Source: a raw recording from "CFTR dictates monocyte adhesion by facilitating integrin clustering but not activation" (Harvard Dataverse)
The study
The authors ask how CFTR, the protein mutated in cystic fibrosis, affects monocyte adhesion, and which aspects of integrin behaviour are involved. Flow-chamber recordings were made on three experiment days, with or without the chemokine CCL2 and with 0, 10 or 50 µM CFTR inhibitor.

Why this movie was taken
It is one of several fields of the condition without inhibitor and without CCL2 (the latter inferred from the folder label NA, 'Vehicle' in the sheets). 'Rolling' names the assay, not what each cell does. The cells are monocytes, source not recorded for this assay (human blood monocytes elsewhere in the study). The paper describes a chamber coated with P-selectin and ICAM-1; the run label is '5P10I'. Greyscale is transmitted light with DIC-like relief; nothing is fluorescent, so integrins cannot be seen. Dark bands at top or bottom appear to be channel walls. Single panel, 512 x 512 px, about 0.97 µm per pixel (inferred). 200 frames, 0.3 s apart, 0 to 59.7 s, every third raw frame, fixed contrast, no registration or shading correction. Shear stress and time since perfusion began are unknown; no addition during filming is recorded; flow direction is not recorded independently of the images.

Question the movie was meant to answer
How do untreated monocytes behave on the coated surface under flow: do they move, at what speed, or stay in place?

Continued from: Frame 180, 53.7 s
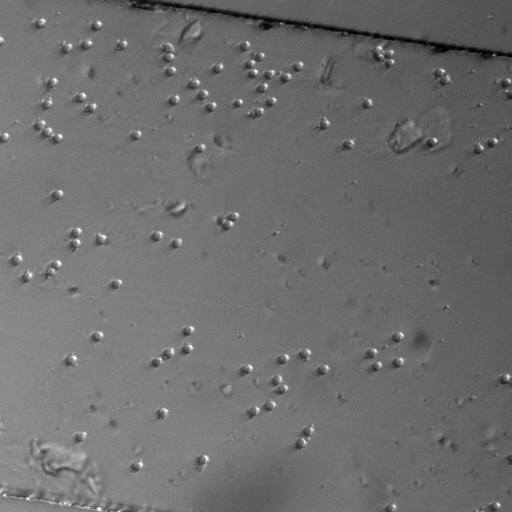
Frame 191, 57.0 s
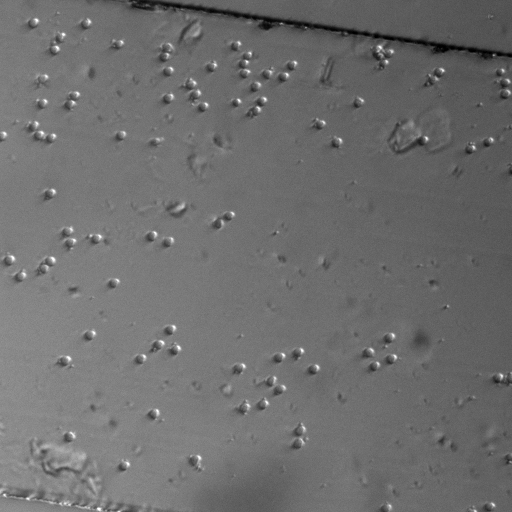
Rolling continues, mostly at 1–5 µm/s, and most released monocytes are caught again. The cell beside the mid-upper debris is blurred at 54.3 s, slips about 25 µm by 54.9 s, then rolls at roughly 5 µm/s with no cell touching it, so surface bonds alone could brake it. After 56.4 s it speeds up again, suggesting few or short-lived tethers.

In the mid-channel pair, a small particle about half a cell wide, perhaps a platelet, rides at the front, stretches ahead of the cells and is gone by 55.8 s, while both monocytes creep on over a speck fixed to the coating: the particle's own contact failed, and the cells kept theirs. In an upper-left pair, the follower swings about 15 µm past its slower partner from 55.8 s, as expected if cell–cell adhesion holds them together.

One aggregate member advances about 7 µm while the others barely move. The cell touching the upper debris still moves under 1 µm, a hold that covers the whole movie so far, but stays round; integrin help, dense P-selectin bonding and debris contact remain unresolved.

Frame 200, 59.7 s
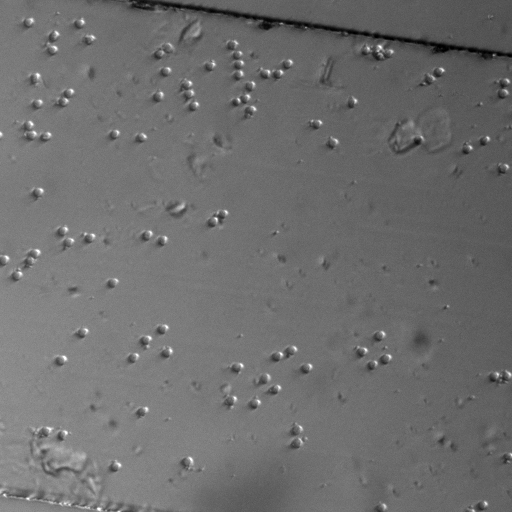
The system ends as it began: P-selectin-type rolling, mostly at 1–5 µm/s. In the upper-left group a monocyte slips about 16 µm between 58.2 and 58.8 s, then slows with no neighbour touching it. The lower-left doublet slips about 10 µm between 58.8 and 59.4 s with its cells side by side, then brakes, so both cells' tethers probably failed and re-formed together. The cell that sped up by the mid-upper debris settles back to about 5 µm/s. Another is blurred against a slow roller beside the lower-left debris at 58.2 s and stops about 15 µm further on by 58.5 s, probably caught from the stream after that contact.

In the aggregate near the wall, the lower member swings round the others to the front between 57.6 and 59.1 s while they barely move. Its hold on the coating fails and re-forms while cell–cell adhesion probably keeps it in the group. A cell near the upstream edge is lost after 57.0 s.

Over the minute, untreated monocytes move by rolling, holding, slipping and re-tethering. The cell by the upper debris holds for the full 60 s, but none spreads, and integrin arrest remains unproven.

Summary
Monocytes cling to the coating by bonds that keep breaking and re-forming, so flow pushes them slowly instead of sweeping them off. From 0 to 59.7 s, most rolled in one direction at about 1–5 µm/s, with a median near 2 µm/s, and a particle passing from the trailing to the leading rim of a lower monocyte over about 10 µm of travel (0–1.8 s) supports true turning. This fits PSGL-1 on P-selectin, although no molecule is visible. When tethers failed, cells slipped tens of micrometres, then usually braked within a fraction of a second (43 µm at 26.7–27.0 s; 16 µm at 58.2–58.8 s). The longest probable flights, 135–140 µm within 0.3 s, imply about 450 µm/s for an untethered cell, some two hundred times the rolling speed. Some cells detached, most clearly at 48–51 s; others arrived from the stream, as at 8.1 and 15.6 s. About 95 cells were present at the start and nearly 90 at the end, so arrivals almost balanced losses. No cell visibly spread.

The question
Untreated monocytes mostly keep moving. They roll at about 1–5 µm/s, with brief holds, fast slips and occasional detachment; staying in place is rare. Among tracked cells, only about 1% of 3 s windows covered less than 1 µm. One isolated cell covers roughly 130 µm in the minute, or 2 µm/s. The exceptions are a round cell beside the upper debris, which never leaves its spot from 0 to 59.7 s, and, late on, most of the aggregate near the wall. The first has weaker relief than the rollers and touches debris, so it may be a damaged or trapped cell instead of an arrested one.

For this field, the movie answers the movement question clearly and gives approximate speeds; long flights are less certain because matches are inferred. It cannot show whether integrins contribute. Even without chemokine they may not be fully resting: in neutrophils, P-selectin binding alone activates β2 integrins near the engaged PSGL-1 within a second (PMC9692129). Without inhibitor fields the movie says nothing about CFTR. Shear is unknown, so speeds are not readily comparable with other studies.

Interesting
1. Released monocytes sometimes brake beside slower ones (15.6, 18.3, 39.0 s), which suggests that contact, perhaps through L-selectin binding PSGL-1, aids capture. The counts do not support a general effect: 14 of 60 slips ended at a new neighbour (23%), as expected from nearby positions along the flow (23%). Contact may matter only for some long flights. Test: compare stopping rates near and away from cells in many fields, with L-selectin blocked.

2. The aggregate near the wall moves about 20 µm soon after arriving (26.7–29.4 s), but most of its members only a few micrometres from 45.0 to 59.7 s. Shared load, growing bond number or integrin activation could strengthen its hold. The slowing is fairly certain, the mechanism a guess. Test: block β2 integrins, omit ICAM-1, and track many aggregates.

3. Fast and slow rollers tend to stay so: in 60 cells followed for most of the minute, mean speeds in the first and second halves correlate (r about 0.7; rank correlation 0.5). This could reflect stable differences in PSGL-1 or monocyte subset, or different coating along their paths. The trend is moderate and cause unknown. Test: track many cells over the same spots, then stain for PSGL-1, CD14 and CD16.

